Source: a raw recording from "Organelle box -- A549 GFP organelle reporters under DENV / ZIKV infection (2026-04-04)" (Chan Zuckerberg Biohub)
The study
Live A549 human lung adenocarcinoma cells, with one GFP-tagged organelle marker per well, were imaged in 3D every 6 h on an Andor Dragonfly spinning-disk confocal under three conditions: uninfected, dengue virus or Zika virus.

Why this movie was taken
It is one of 8 fields from the dengue well (C2) of the NCLN line; Zika (C3) and uninfected (C1) wells were filmed with the same marker, layout and fixed contrast. Left panel: GFP-tagged NCLN, a marker for endoplasmic reticulum, as a maximum projection that may not span the cells' whole depth, shown with gamma 0.7; the brightest parts can saturate. Right panel: one plane of label-free phase reconstructed from brightfield. Scale 0.352 µm per pixel. There are only 5 frames, at 0, 6, 12, 18 and 24 h after the first; filming began a few hours after virus was added, at an unstated dose. No channel reports which cells are infected. Cells can move, divide or detach unseen between frames. Bleaching, drift and focus are uncorrected. Fields of one well may overlap and are not independent replicates.

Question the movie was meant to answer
Do the NCLN-GFP signal and the cells' appearance and number change over 24 h in a dengue-virus-treated well, and if so how?

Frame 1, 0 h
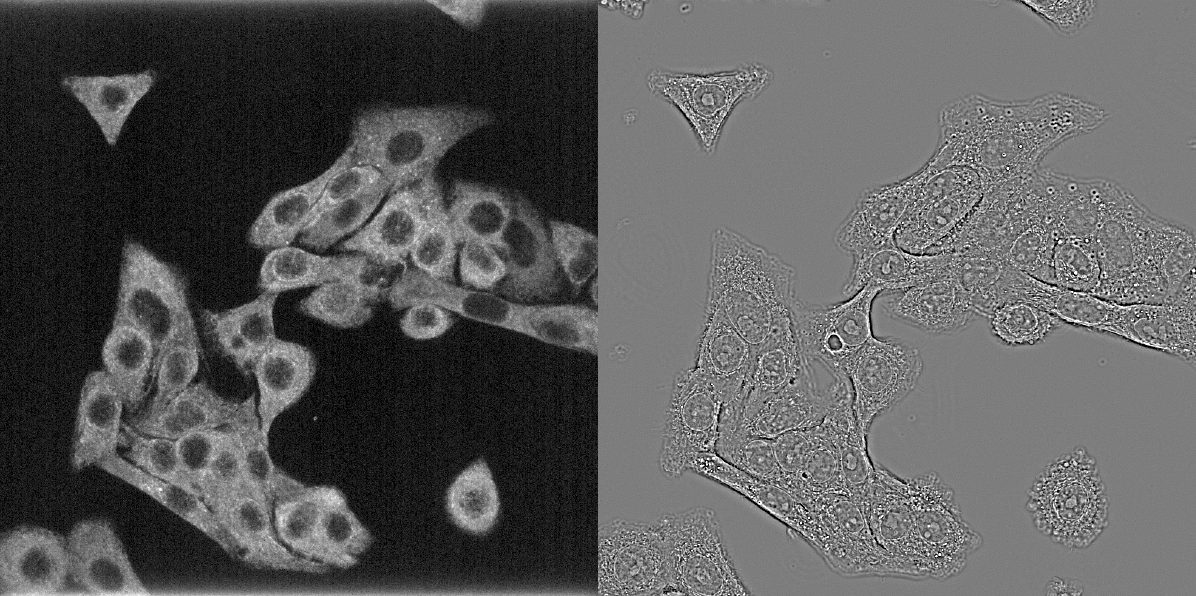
These A549 cells are lung epithelial cells carrying a GFP tag on NCLN (nicalin), an ER membrane protein. In other work, nicalin joins TMEM147 and NOMO in a complex at the translocon, where ribosomes help thread multi-spanning proteins into the membrane. Dengue depends on this same organelle: its RNA is translated at the ER into a polyprotein with many membrane spans, its replication vesicles are invaginations of ER membrane, and new virions bud into the ER lumen. The experiment asks whether that use of the ER alters NCLN abundance or distribution, and whether the cells survive it.

At this point the ER looks ordinary. NCLN-GFP fills the cytoplasm, is excluded from the nuclei, and is often stronger around the nucleus, where ER is dense and joins the nuclear envelope, thinning toward flat cell edges. Brightness differs moderately between neighbours, probably through thickness as well as expression. The cells are mostly spread and attached in loose islands with open space to grow into, plus a few singles; one cell bridging two islands holds a round, NCLN-free vacuole. I see no widespread rounding or blebbing. Virus was added hours ago, so this is an early time point rather than a pre-infection baseline, and nothing identifies infected cells.

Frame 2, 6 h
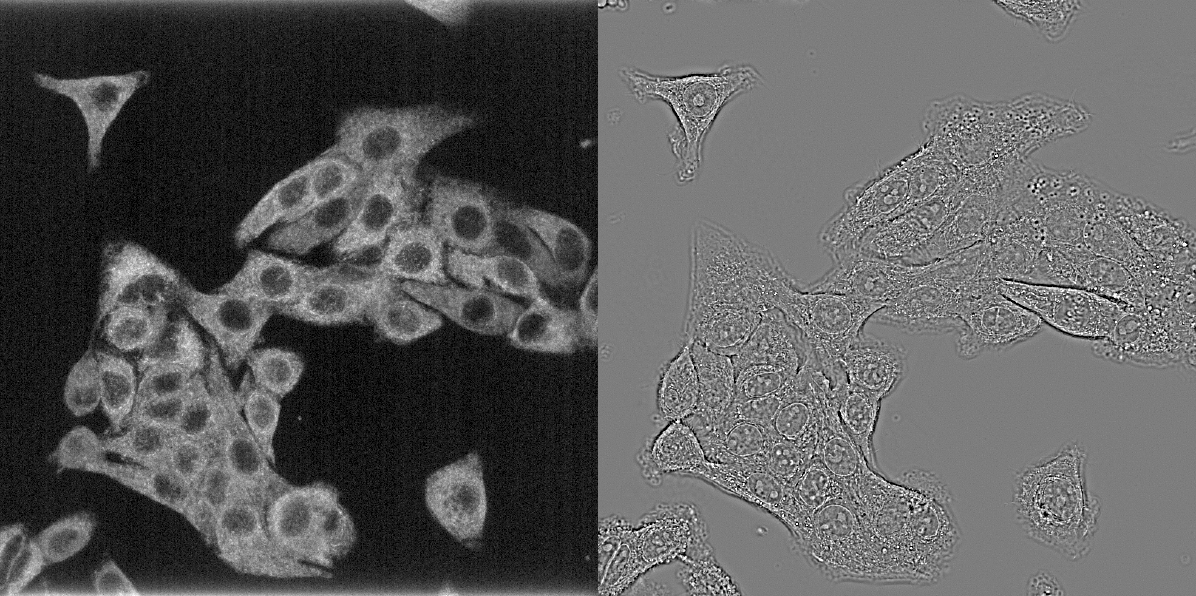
The A549 cells keep migrating and probably proliferating, and their ER shows no clear sign of viral remodelling yet. The two islands have closed the gap between them: cells of the bridge have spread into a broad sheet that meets the left island, while the lone triangular cell has drawn out a long, tapered process. Along the left island, pairs of smaller, compact cells now sit where single larger ones were, both at its outer edge and below the bridge. These are probably daughters of divisions between frames, though migration could also bring neighbours together.

NCLN-GFP keeps similar overall brightness and still fills the cytoplasm around dark nuclei. Brighter perinuclear rims mostly mark compact cells, where ER is probably stacked more thickly. One large cell in the left island has an irregular, indented NCLN-free area against a neighbour, perhaps a deformed nucleus or overlap. The bridge vacuole is no longer evident. Without widespread rounding or loss, infection may be early, limited, or simply invisible to this marker.

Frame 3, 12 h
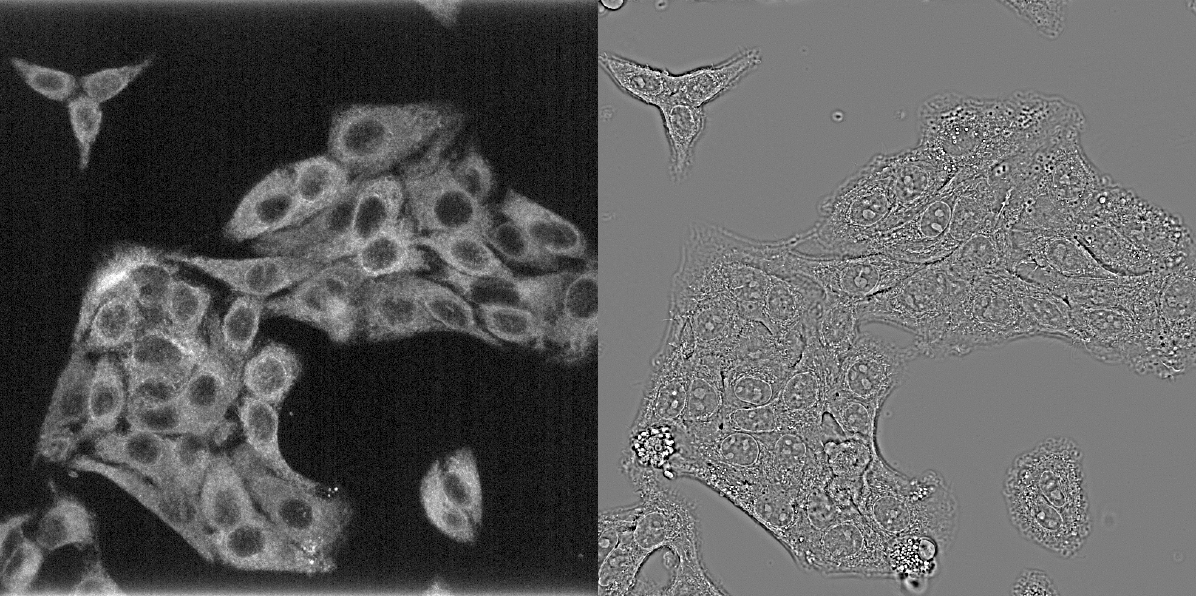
The A549 cells are still proliferating, but the first likely deaths now appear. The lone triangular cell has been replaced by three small cells, one in each arm and each with its own nucleus. A tripolar division, plausible in an aneuploid cancer line, would explain this; two quick divisions or an unseen arrival are less likely. The isolated cell beside the right side of the left island is now two abutting cells, probably sisters.

On the left island's margin, a compact cell at the outer edge and part of the large cell cluster at the lower tip have given way to clumps of tightly packed blebs. These hold little NCLN-GFP beyond faint rims and a few bright specks, as expected if ER broke up with the dying cells. Dengue can kill cells, but so can ordinary culture turnover, so the cause is open.

Elsewhere NCLN remains cytoplasmic and often perinuclear; single ER tubules are not resolved, so finer remodelling could be missed. The cell at the island's upper corner has a bright crescent along the outer margin, beside an irregular NCLN-free area: perhaps ER crowded or thickened there, not specifically viral remodelling.

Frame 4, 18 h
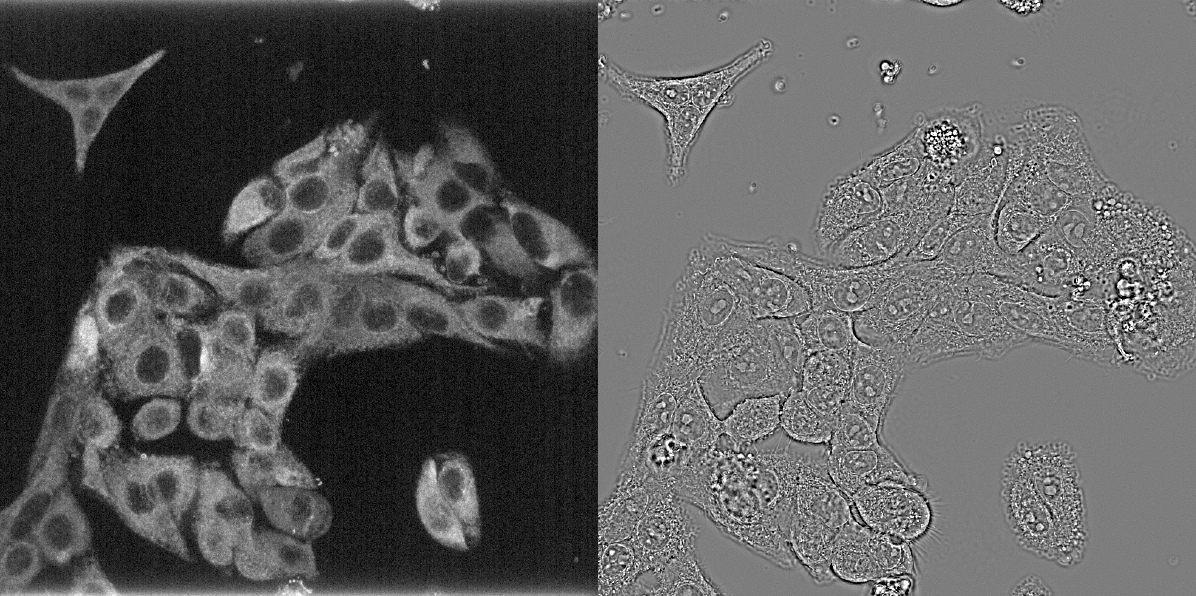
Cell death is spreading through this field while growth slows. The large cell at the top of the bridge island has been replaced by a clump of blebs holding only NCLN-GFP specks. Vesicle-laden material also covers the island's far end, where NCLN is patchy, and within this island a small rounded cell with bright NCLN sits among fragments. In the left island, a large mass of vesicles lies over a region where NCLN still outlines an ordinary-looking cell with two nuclei; it could be remains resting on or taken up by a neighbour, or vacuoles in a failing cell. Nearby cells have pulled in and rounded, and those at the lower tip have left fine retraction fibres. NCLN-poor gaps have opened between them, but phase still shows material there, probably thin, ER-poor lamellae or debris.

Surviving cells keep cytoplasmic NCLN at broadly similar brightness. The few brightest areas are compact, including a patch on the left island's outer edge and a band beside an NCLN-free area in its interior, which suggests crowded ER rather than increased NCLN. In uninfected fields of this line, bleb clumps are rare at this time and cells keep spreading, so ordinary culture turnover is a poor explanation; dengue fits better, though no infection marker links it to the dying cells.

The triangular trio now looks like one cell with three central nuclei, so my three-daughter reading needs revising: cytokinesis was probably incomplete and its furrows regressed, though fusion is possible.

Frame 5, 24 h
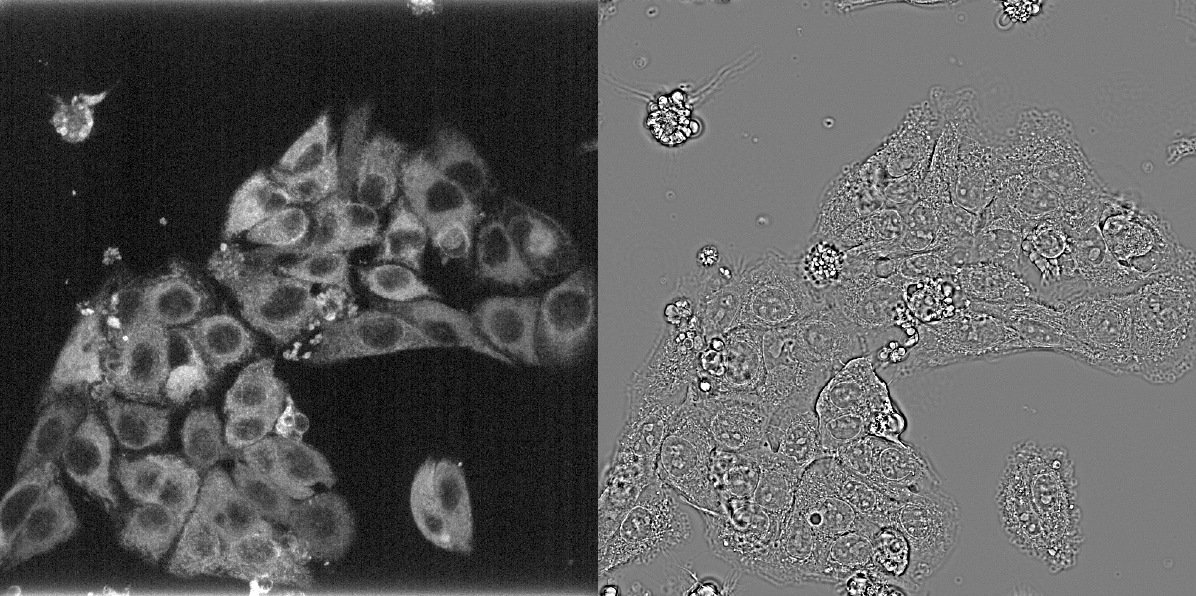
The A549 population keeps losing cells one at a time while many survivors stay attached and re-spread. The trinucleate triangular cell has collapsed into a ball of blebs, leaving thin retraction fibres where its arms adhered. This looks apoptosis-like, and a failed division could have contributed as readily as dengue. New bleb clumps sit where the islands meet and along the left island's margins. Several are brightly NCLN-positive, probably because ER membrane is packed into small fragments, not because NCLN rose.

Recovery is partial. The rounded cells at the left island's lower tip have flattened again, and vesicle-laden material at the bridge island's far end has largely cleared to show large intact cells. Beside them, however, two cells are shrunken and rounded, one with NCLN gathered into a bright central mass inside a dim outline, so damage persists there.

Most survivors keep cytoplasmic, often perinuclear NCLN at similar brightness. Inside the left island, the bright band seen at 18 h beside an NCLN-free area is now a compact bright mass in nearly the same place; it is about 45 µm from where the 12 h crescent lay and is probably a different cell. Nuclei number roughly 45, as at 12 h, so deaths may be offsetting divisions. Uninfected fields instead keep filling in with few bleb clumps. That contrast makes a dengue effect on survival likely, but not on NCLN itself, and without an infection marker no single death can be assigned to the virus.

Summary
NCLN (nicalin) is an ER membrane protein, known from other work to act at a translocon complex for multi-spanning proteins (PMC7505659). Dengue makes its polyprotein and builds replication vesicles at the same membranes (PMC4926180).

At 0 h the A549 cells are attached in loose islands, with NCLN throughout the cytoplasm and often denser around nuclei. By 6 h migration has widened the one-cell bridge between the islands, and smaller paired cells suggest division. At 12 h a lone cell has become two, probably sisters, and a triangular cell has become three connected small cells. The first bleb clumps appear in the left island. By 18 h the large cell at the top of the bridge island has been replaced by blebs, the trio looks like one trinucleate cell, and left-island cells have retracted. By 24 h the trinucleate cell has collapsed and more bleb clumps have formed, while some retracted regions have re-spread. Growth early on gives way to a balance of division and death, and most survivors keep an ordinary-looking ER.

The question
Largely answered for this well, but not for cause. NCLN-GFP shows no dengue-specific change: in-cell brightness drifts down by roughly 15% over 24 h, and uninfected fields drift down by about as much, so bleaching or thinner, more spread cells could explain it. The cytoplasmic, often perinuclear pattern persists. Exceptions are a few bright compact cells and bleb clumps, where packed ER is a likely cause.

Appearance changes. High-contrast, bleb-like material rises from about 300 µm² at 0 h to 900 at 18 h and 2,000 at 24 h. Two other dengue-well fields reach about 2,000–2,400 µm²; three uninfected fields hold only about 70–130 µm² at 24 h. Growth also stalls. NCLN-positive area rises until 12 h, then falls slightly, ending about 1.15 times its start, against 1.4–1.8 times in the uninfected fields, which never stop expanding. Nuclei number roughly 36 at 0 h and about 45 at both 12 and 24 h, by eye. The excess death and stalled growth therefore go with the dengue well. Infected cells are unmarked, filming began after virus addition, and each condition is one well whose fields may overlap, so well effects and virus cannot be fully separated.

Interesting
1. A trinucleate cell probably arose by failed cytokinesis. One nucleus at 6 h, three cell bodies at 12 h and one shared body at 18 h fit furrow regression after tripolar division; in chrysotile-treated human cells, multipolar divisions were often followed by re-fusion of the daughters (PMC4891019). Collapse by 24 h could reflect mitotic failure or infection. I am moderately confident. Minute-scale imaging with chromatin and membrane markers, with and without virus, would test this.

2. Vesicle-rich cells may be prone to die. Phase shows round vesicles in the top bridge-island cell from 0 to 12 h, before blebs appear there at 18 h, and in the far-end region that later holds vesicle-laden material. They could be lipid droplets or vacuoles. Confidence is low: vesicle-rich cells also occur in uninfected fields, where they stay intact, so vesicles alone do not predict death. Lipid and lysosome dyes, a caspase reporter and viral dsRNA staining would help.

3. ER may condense in a few cells. The left island has a bright marginal crescent at 12 h and, probably in another cell, a bright band at 18 h that becomes a compact mass at 24 h beside an NCLN-free area; a rounded bridge-island cell also has a central NCLN mass at 24 h. Viral remodelling, crowding or early death could explain it. Confidence is low; staining for dengue NS3 and a second ER marker would distinguish these.

